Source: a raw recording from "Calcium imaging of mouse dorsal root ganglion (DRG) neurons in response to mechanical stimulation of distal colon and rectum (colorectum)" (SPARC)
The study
The authors keep mouse colorectum, spinal nerves and dorsal root ganglia (DRG) connected ex vivo, stimulate the colorectum mechanically and then chemically, and image the ganglia to find which sensory neurons respond and where they lie.

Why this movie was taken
It is one of many routine recordings across ganglia, focal layers ("Lyr2" is probably one) and stimuli, not chosen for its content. It shows the L1 DRG of a female mouse, 20.1 weeks, zymosan group (not explained in the record). VGLUT2 sensory neurons express the calcium sensor GCaMP6f (brighter when calcium rises); only a small share of a ganglion's neurons serve the colon. The stimulus, read from the file name, is fluid flow along the colorectal lining (mucosal shear); onset times are not recorded. Widefield. Top: fluorescence as deposited, reduced in size. Bottom: the same field aligned, each spot's rise over baseline relative to its surroundings (black none, white 4%), lightly smoothed; it hides field-wide changes, and focus shifts, movement, debris or dust can light it up. 175 frames, 0 to 34.8 s, one in 12 kept, so brief events can be missed. The recorded frame rate and pixel size do not fit this file, so timing is uncertain and scale unknown.

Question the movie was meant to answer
Do any neurons in this ganglion change calcium during mucosal shear, and if so, which and when?

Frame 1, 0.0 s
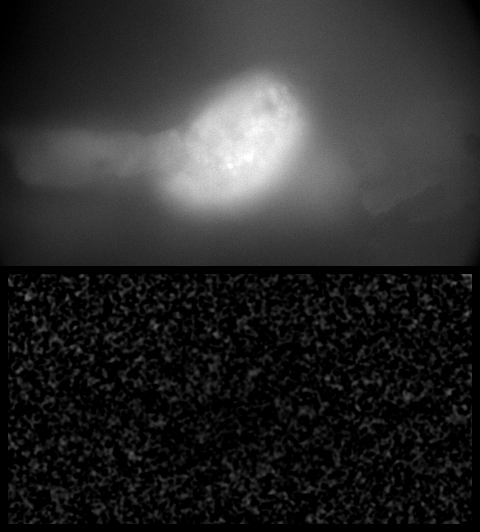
The L1 ganglion is at rest at the start, with no neuron yet showing a calcium rise that stands out. It is the bright oval body, packed with sensory cell bodies, and the dimmer band leaving one end is probably its nerve or dorsal root, where axons carry less GCaMP6f than the somata. Each neuron is pseudounipolar: one axon branch reaches a peripheral target and the other enters the spinal cord. From other work, L1 afferents reach the colorectum mainly through the lumbar splanchnic nerves, and only a few somata here should serve it.

Mucosal shear should deform endings in or near the lining and open mechanically gated channels. If spikes follow and invade the soma, voltage-gated calcium channels open and GCaMP6f brightens within a fraction of a second, then fades more slowly as calcium is cleared. The test is therefore whether isolated, soma-sized spots light up.

A small cluster near the middle of the ganglion is already brighter than its neighbours, but steady brightness may reflect strong expression, higher resting calcium or better focus, not firing. The rise map holds only fine grain, as strong outside the ganglion as within it, so it is noise. Whether flow has begun is unknown.

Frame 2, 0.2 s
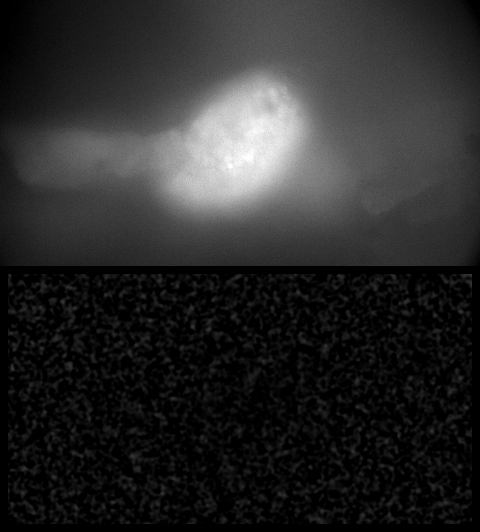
The ganglion's neurons stay at rest over this fifth of a second: no soma-sized spot rises above the grain, and the middle cluster keeps the same brightness relative to its neighbours. The rise map becomes fainter everywhere, outside the ganglion as much as within it, and its specks do not persist from one frame to the next. Calcium decay in neurons could not produce that, because it would be confined to cell bodies, so the fading is a change in image noise.

The silence does not yet say whether colonic afferents here ignore shear. Flow may not have started, and any responding cells could lie above or below this focal layer. A single spike might also raise somatic calcium too little to show through the ganglion's out-of-focus glow. The steady cluster slightly favours strong expression, resting calcium or focus over a burst of firing, but the interval is too short to decide.

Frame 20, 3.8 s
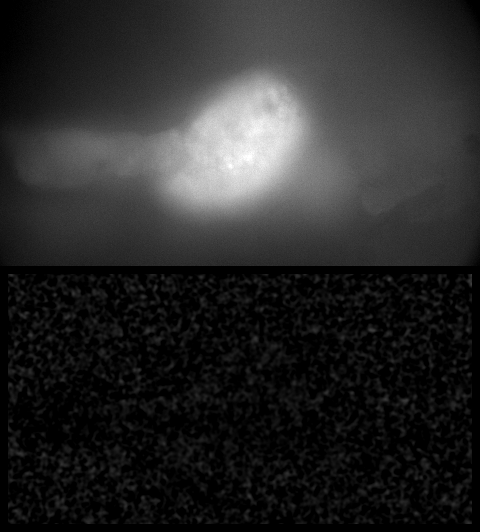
No neuron in the ganglion shows a convincing calcium response over these 3.6 seconds, and by the end no soma-sized spot stands out from the grain. The middle cluster stays brighter than its neighbours, now for several seconds. That strengthens the case for strong GCaMP6f expression, higher resting calcium or better focus, although steady firing could also hold calcium high.

One faint disturbance crosses the upper-middle ganglion. At 1.4 s a weak patch brightens beside a dimmer one; by 2.0 s the brightening lies roughly where the dimming had been, and by 2.6 s it is gone. A spiking soma should brighten in place and then fade, without a dark partner that changes sign. Slight tissue movement, a focus shift or something drifting across the light path is therefore more likely. If shear has begun, colonic afferents in this layer have not visibly responded, but events between kept frames could be missed.

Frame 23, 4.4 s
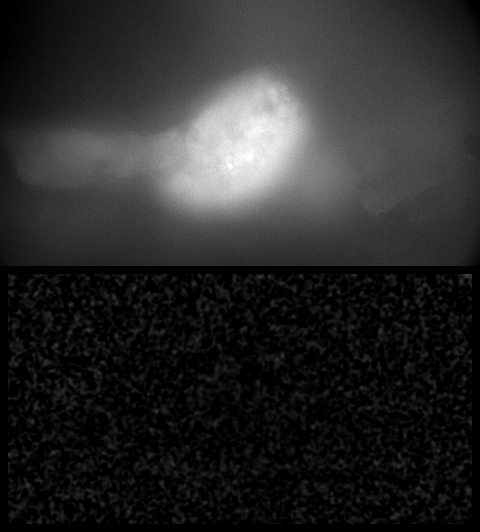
The ganglion's neurons remain quiet over this 0.6 s: no soma-sized spot brightens and holds its place, and the faint specks in the rise map reshuffle from frame to frame inside and outside the ganglion alike. The middle cluster keeps its brightness relative to its neighbours, so nothing here suggests a new burst of spikes in those cells.

The whole field does brighten, recovering by 4.4 s from a brief dip centred on 3.8 s, which the rise map hides. The dip took about 1 to 2% from the ganglion but 4 to 5% from cell-free background, so it was a change of light and not neurons losing calcium. The extreme corner of the field, far from any cell bodies, is brightest at 4.2 s; it was also raised at 0 s and from about 3 s, so it is an edge effect of slight movement or uneven illumination.

The disturbance seen earlier in the upper-middle ganglion does not return as a clear spot, which fits a passing optical change better than a repeatedly firing afferent. If shear is already on, the colonic neurons in this layer are either few, out of focus or not firing enough to lift somatic calcium above the noise.

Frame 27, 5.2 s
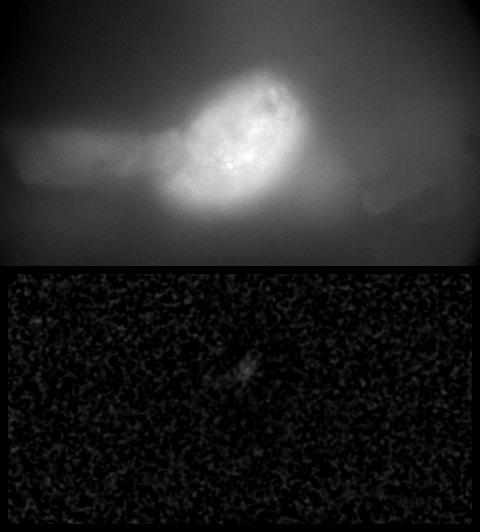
A small part of the upper-middle ganglion brightens within 0.2 s at 5.2 s, probably because the tissue has just been pushed and less likely because neurons there have fired. The ganglion is quiet through 5.0 s. The patch reaches only about 1% above baseline, with a weaker tail toward the nerve-like band, and is broader and softer than the small bright spots of the middle cluster. A sudden onset would suit spikes opening a soma's calcium channels, but the area is the one that gave the sign-changing disturbance at 1.4 to 2.0 s.

Companion recordings of this ganglion point to movement. In another focal layer under the same stimulus the same area lights at almost the same moment, and in distension recordings it lights as pressure steps shift the ganglion. A single neuron would not be expected to behave alike in different focal layers whenever the tissue moves. The push could therefore be the first mechanical sign of flow reaching the colorectum, though one frame cannot show that. An out-of-focus active neuron is still possible; it should hold its place and fade gradually. The middle cluster does not change.

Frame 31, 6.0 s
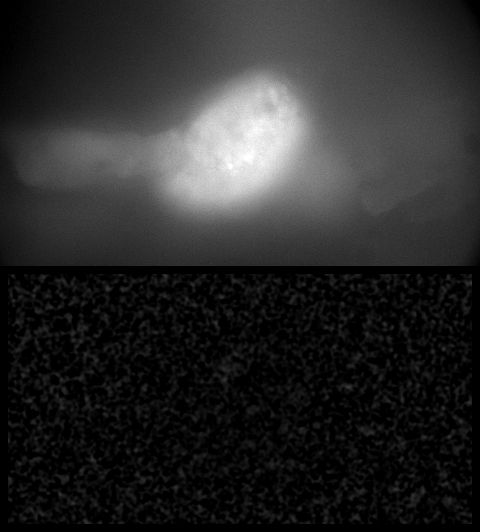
The ganglion starts to shake, and the brightening in its upper-middle region behaves as tissue movement and not as a neuron's calcium response. The patch is clearest at 5.4 s, then loses most of its strength by 5.6 s. What remains lies closer to the nerve-like band, and by 5.8 s the original spot is as dark as, or darker than, its surroundings. Only a trace of the displaced patch is left at 6.0 s. The whole ganglion also jerks by a very small amount between 5.6 and 6.0 s.

Calcium in a spiking soma should fade in place as pumps and buffers clear it. In other work GCaMP6f in DRG somata takes about 1 to 2 s to return to baseline (PMC6513768), far longer than this reversal. A brief response followed by weak activity in a neighbouring neuron remains possible, but the similar behaviour at 1.4 to 2.0 s favours something that shifts. The middle cluster stays steady, so no convincing neuronal response has appeared, although the new motion may mean that flow has begun.

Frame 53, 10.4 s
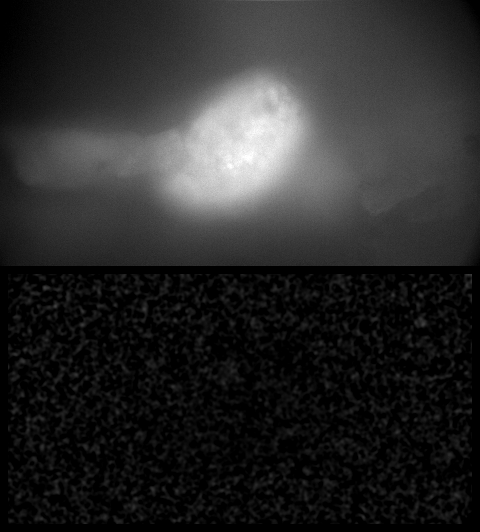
The ganglion is now being rocked regularly, probably by the flow stimulus, while its neurons show no convincing calcium response over these 4.4 s. Two neighbouring spots in the upper-middle region brighten and dim in opposition, one rising as the other falls, by about 1% several times in every few seconds, and the whole ganglion trembles very slightly at the same rhythm. In the smoothed rise map this appears as an irregular flicker: a patch at 6.8 s, none at 7.4 s, a thin oblique streak at 9.0 s, a faint patch at 10.4 s. The rhythm is about two per second in the kept frames, but skipping frames may disguise a faster one.

A soma firing in bursts would relight with one outline and fade over a second or so; it would not trade brightness with its neighbour in step with tissue movement. With no heartbeat or breathing ex vivo, a pulsing flow pulling through the colon and nerves is the likeliest driver. A companion shear recording of this ganglion shows the same tremor starting at nearly the same time, and its distension recordings show step-like displacements instead. Flow therefore probably began at about 5 s.

The middle cluster stays steady, so strong expression, high resting calcium or better focus still explain it best.

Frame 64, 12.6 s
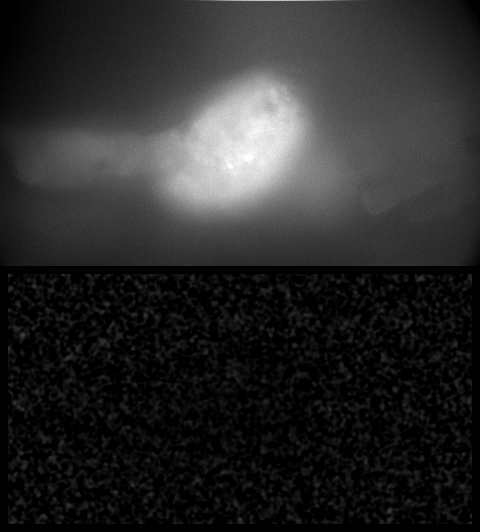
The ganglion keeps rocking and its neurons still show no convincing calcium response. The two upper-middle spots go on exchanging brightness at the same rhythm, which the rise map blurs into a faint patch at 10.4 and 10.8 s, little at 11.2 s, a small crescent at 11.6 s and almost nothing by 12.6 s. A soma loaded with calcium would light as a filled spot and fade in place, whereas a crescent, and brightening paired with dimming, are what a brightness boundary gives when tissue slides or tilts. Because the rocking began abruptly near 5 s and has been steady since, it is the best available sign that flow is on, although the movie carries no stimulus record.

One tiny spot between that region and the middle cluster brightens by about half a percent at 11.0 to 11.4 s. It lies where a neuron pulses during shear in a companion recording at another focal layer, so it could be that cell seen out of focus, but other places in the ganglion fluctuate as much by chance and I do not count it.

The middle cluster shows no new rise.

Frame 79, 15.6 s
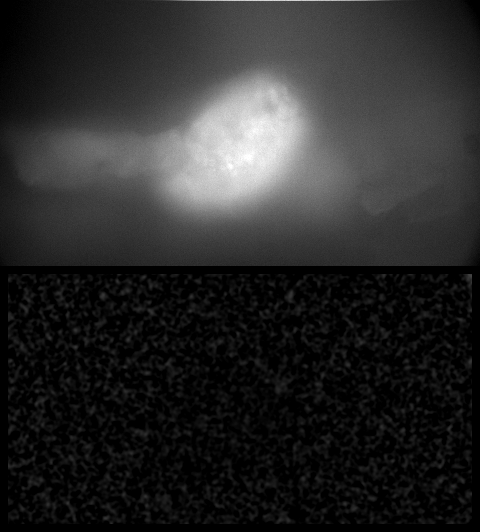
The ganglion's neurons stay quiet over these 3 s, with no soma-sized spot rising clearly above the grain and then fading in place. The rhythmic rocking continues: the two upper-middle spots still trade brightness from frame to frame, with a patch at 14.8 s, so the stimulus that probably drives it appears to be still on.

A faint patch appears on the flank of the ganglion away from the nerve-like band. It is clearest at about 15.2 s, some 0.4% above baseline, and is already weakening at 15.6 s. An afferent firing briefly could give such a rise, but several other places in the ganglion reach the same height by chance at some time, so it is a candidate at most. The middle cluster and the thin tissue edge beyond the ganglion keep their sharpness within ordinary fluctuation, so no focus change is evident. A shear response in this layer remains undemonstrated, about 10 s after flow probably began.

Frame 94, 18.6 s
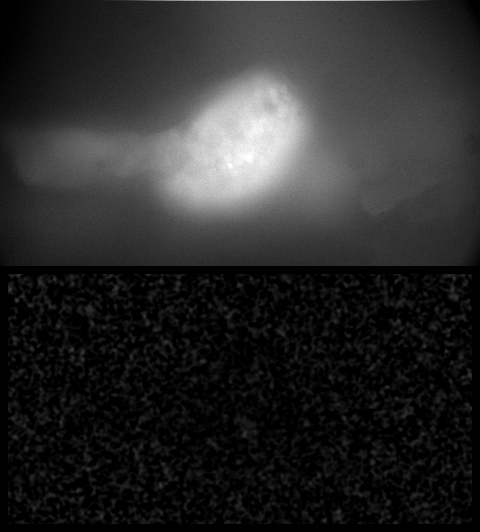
One or a few cell bodies at the edge of the middle cluster are probably taking up calcium, the first candidate response that holds its place. A faint patch appears there quite abruptly at 16.8 s, is clearest at about 17.8 s at some 0.6% above its surroundings, and is weaker but still present at 18.6 s. It has no dark partner and does not follow the rocking that continues in the upper-middle ganglion, so it is unlike the movement signal there. Spikes repeatedly invading a soma would keep its calcium raised in this way; in other work the GCaMP6f signal of DRG somata otherwise returns to baseline within 1 to 2 s (PMC6513768).

The rise is small beside the 3% or more reported there for single spikes, and the patch is broader than a sharply focused responding soma, so the source may lie out of focus under the tissue glow. The cluster's sharpness does not change beyond its usual scatter, but a slight local focus change is not excluded. If flow began near 5 s, this cell starts some 12 s later, which is late for a direct response to flow onset.

The flank patch at 15.6 s does not persist, so it was probably noise or a brief optical change.

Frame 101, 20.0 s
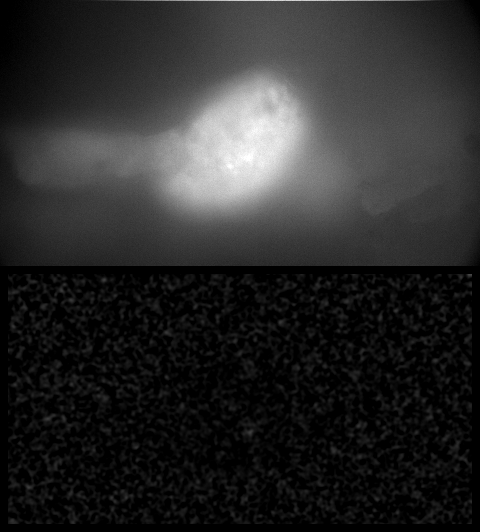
One or a few cell bodies at the edge of the middle cluster still hold slightly raised calcium. The faint patch stays at the same site throughout these 1.4 s, lowest at about 18.8 s and stronger again by 19.6 to 20.0 s, more than 3 s after it appeared. It neither reverses nor drifts away, although the upper-middle ganglion keeps rocking.

A lasting, uneven rise could mean that an afferent keeps firing at a low and changing rate, each spike adding calcium before the last load is cleared. A lasting small focus offset is the main alternative. The sharpness of the neighbouring bodies only fluctuates from frame to frame, with no step matching the patch, which mildly favours calcium; the brightest of them sit at the top of the display range and cannot show whether they brighten too. Larger displacements of the same ganglion in its distension recordings do not light this site, so simple movement is unlikely. Calcium entry is therefore probable, but a link to shear is unproven.

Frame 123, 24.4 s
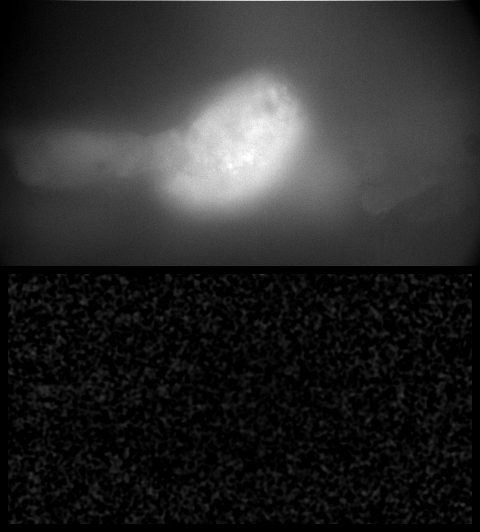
One or a few cell bodies at the edge of the middle cluster keep their faint calcium-like rise for most of this interval, then lose it. The patch weakens at 20.8 s, is clearest at about 22.2 s, remains at 23.6 and 24.0 s and sinks into the grain by 24.4 s. It has thus stayed at one site for about 7.5 s, averaging half a percent, with fluctuations. That suits a neuron firing slowly or irregularly whose calcium is cleared once its spikes stop, since GCaMP6f in DRG somata is reported to return to baseline within 1 to 2 s (PMC6513768).

A faint broad rise along the edge of the nerve-like band at 24.4 s, with no cell bodies there, suggests that the preparation shifted slightly as the patch went, so a focus change could have helped to end it. The upper-middle rocking, however, continued throughout the patch and is still present, so ordinary tremor did not make or remove it. I keep this site as the best candidate for calcium. If the rocking marks flow, the rise both began and ended while flow was still on, so it tracks neither flow onset nor flow offset.

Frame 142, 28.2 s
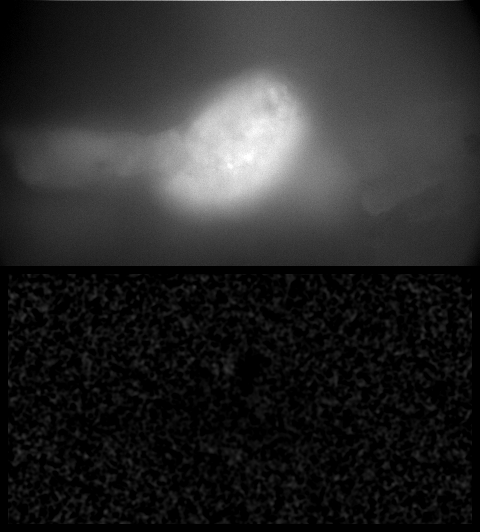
The rhythmic rocking of the ganglion stops at about 27.4 s, which probably marks the end of flow. Until then the two upper-middle spots exchange brightness as before, with a dark area at 25.6 s that is gone by 26.4 s. Afterwards the exchange slows, and at 28.2 s the area rests with one side dim and a weak bright patch on the side nearer the nerve-like band. The companion shear recording of this ganglion loses its tremor at nearly the same time. A firing soma would not produce such a recurring dark partner, whereas an intensity boundary shifted by tissue movement would.

The middle-cluster cells do not regain their faint rise during these 3.8 s, so the best candidate for a calcium response falls silent about 3 s before flow probably ends and does not answer its end. If an afferent there was firing, it has stopped or its calcium load is now too small to detect. A drift in focus that has since reversed would look the same.

The ganglion makes its largest jerk, still very slight, at 24.6 s, which accounts for the broad rise seen along the nerve-like band at 24.4 s and its absence by 25.0 s.

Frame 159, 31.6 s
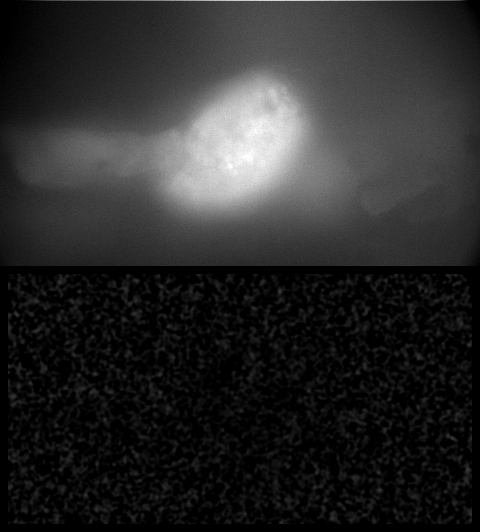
The ganglion lies almost still, as before about 5 s, and its neurons stay quiet over these 3.4 s. No soma-sized spot brightens and holds its place, and the middle-cluster cells do not regain their faint rise, now absent for about 7 s. If an afferent there was firing, it has not resumed detectably, and no cell brightens in the seconds after the rocking stops.

The upper-middle ganglion now changes only slowly and weakly. The dark area is gone at 28.8 s, back at 29.4 s, weak at 30.0 s, present again at 30.4 s beside a faint bright patch, and lost at 31.0 s, with only a doubtful trace at 31.6 s. Calcium removal and re-entry in a soma would hardly produce paired dips and rises like these, so residual settling of the tissue is more likely. The quick rhythmic exchange seen under probable flow is absent. Any response to shear in this layer remains undemonstrated.

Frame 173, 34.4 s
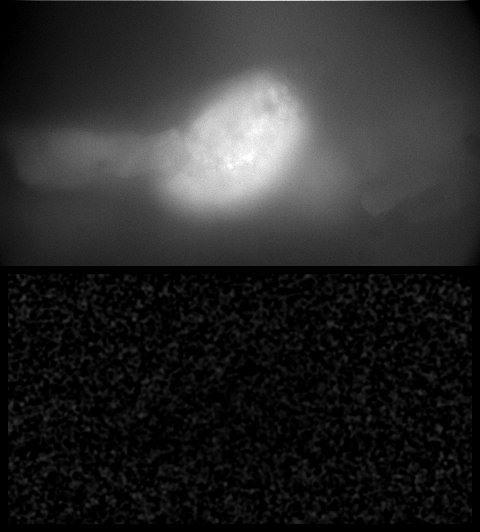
The ganglion's neurons end the recording as quiet as they began: no soma-sized spot brightens and holds its place over these 2.8 s. The middle cluster keeps its high steady brightness, but its faint rise of about 17 to 24 s has not returned in some 10 s, so that single episode remains unconfirmed. The upper-middle ganglion dims at 32.0 and 32.6 s, now on the side nearer the nerve-like band, then nearly matches its surroundings from 33.0 s, again more like slow settling than calcium leaving a soma.

The answer for this layer is therefore no demonstrated response to shear, with one probable but weak calcium rise in the middle cluster. The rocking from about 5 to 27 s suggests that flow was delivered, so most neurons in this layer were silent through it. That does not show that L1 colonic afferents are insensitive to flow: a companion recording at another focal layer shows one neuron pulsing within that same period. Few somata here should serve the colon, and those that do may lie out of focus, fire too little to lift somatic calcium above the tissue glow, or have endings the flow barely deforms.

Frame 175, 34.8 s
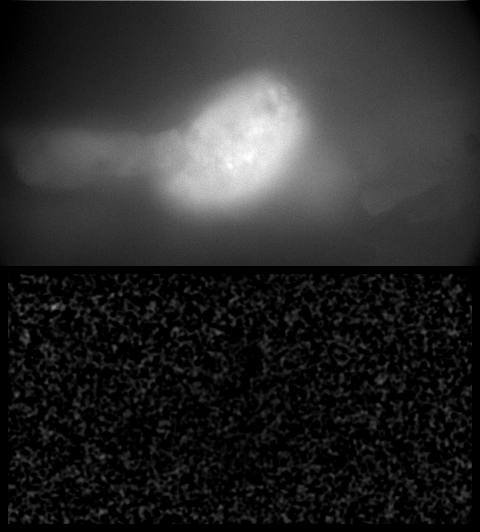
The ganglion's neurons show no calcium response in the last 0.4 s: no soma-sized spot rises above the grain, and the middle cluster stays steadily bright without regaining its faint rise. The grain strengthens across the whole field at 34.8 s, and its brightest specks lie well outside the ganglion, where there are no cell bodies. As at 0.0 s, this is noise, probably because less averaging is possible at the ends of the recording, and it cannot be read as a late response.

A small dark area in the upper-middle ganglion is faintly present at 34.6 and 34.8 s. Its recurrence fits slow settling of the tissue better than calcium leaving a soma, and the rhythmic rocking has not resumed. The conclusion stands: no demonstrated shear response in this layer, and one weak calcium-like rise in the middle cluster at about 17 to 24 s, while flow was probably on.

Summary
L1 sensory neurons send one axon branch to the periphery and one into the spinal cord. If mucosal shear opened mechanically gated channels in colorectal endings, spikes invading the soma should admit calcium and brighten GCaMP6f in a fixed, soma-sized spot that fades gradually.

No neuron did this strongly. From about 5.2 to 27.4 s the ganglion instead trembled slightly and regularly, and two neighbouring upper-middle spots traded brightness at the same rhythm, starting with the conspicuous patch at 5.2 to 5.4 s. That is movement, not calcium, and probably comes from the flow itself. Before and after, the ganglion was nearly still apart from slow changes at the same place. The middle cluster stayed bright throughout, and one or a few cells at its edge held a further rise of about half a percent from 16.8 to 24.2 s, which did not follow the tremor. A field-wide dip in light at 3.8 s and stronger grain at 0 and 34.8 s are not neuronal.

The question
The movie answers only partly: no neuron in this layer shows a demonstrated response to shear. The best candidate is the middle-cluster rise at 16.8 to 24.2 s, clearest at about 17.8 and 22.2 s. It is probably calcium, because it holds its place, is the most persistent local rise inside the ganglion, and is absent at that site in three companion recordings, two of them with larger tissue displacements. It is weak, broader than a sharply focused soma and seen once, so focus drift is not excluded.

Flow onset is unrecorded, but the tremor probably dates it to about 5 to 27 s. A companion shear recording of this ganglion trembles over nearly the same period, and its distension recordings show steps of about 5 s, the published step length (PMC6513768), so the time labels are roughly right. A shear recording from a T12 ganglion of another mouse shows no such tremor, so this marker depends on the preparation. On this reading the candidate began some 12 s after flow onset and ended 3 s before its end, so it could be a delayed response or spontaneous firing. In the companion shear recording, at another focal layer, a different and compact spot pulses by 1 to 1.7% several times within the flow period only. Silence here therefore cannot be extended to the whole ganglion: responders may be out of focus or too weak to detect.

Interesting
1. Middle-cluster cells are persistently brighter than their neighbours. They may express more GCaMP6f, hold higher resting calcium or simply lie in focus; the brightness is certain, the cause is not. A focal stack, a calcium-insensitive co-reporter and sodium channel block would help separate these. Repeated timed flow would test whether the 17 to 24 s rise recurs.

2. The ganglion rocks rhythmically during what is probably the flow period. A pulsing flow tugging the tissue through its nerves is the likeliest source; gut contractions are less likely if nifedipine was in the bath, as in a related published preparation (PMC6513768). The movement is clear, its source a guess, and keeping one frame in 12 may disguise its true rate. Recording pump pulses and every frame, then clamping the nerve, would test this. A hidden active neuron should persist when movement stops.

3. The end of the ganglion farthest from the nerve-like band contains small dark gaps among bright bodies throughout. They could be neurons without VGLUT2-driven GCaMP6f, vessels or connective tissue. The gaps are clear, their identity unknown. Staining the same ganglion for neuronal, VGLUT2 and endothelial markers would identify them.

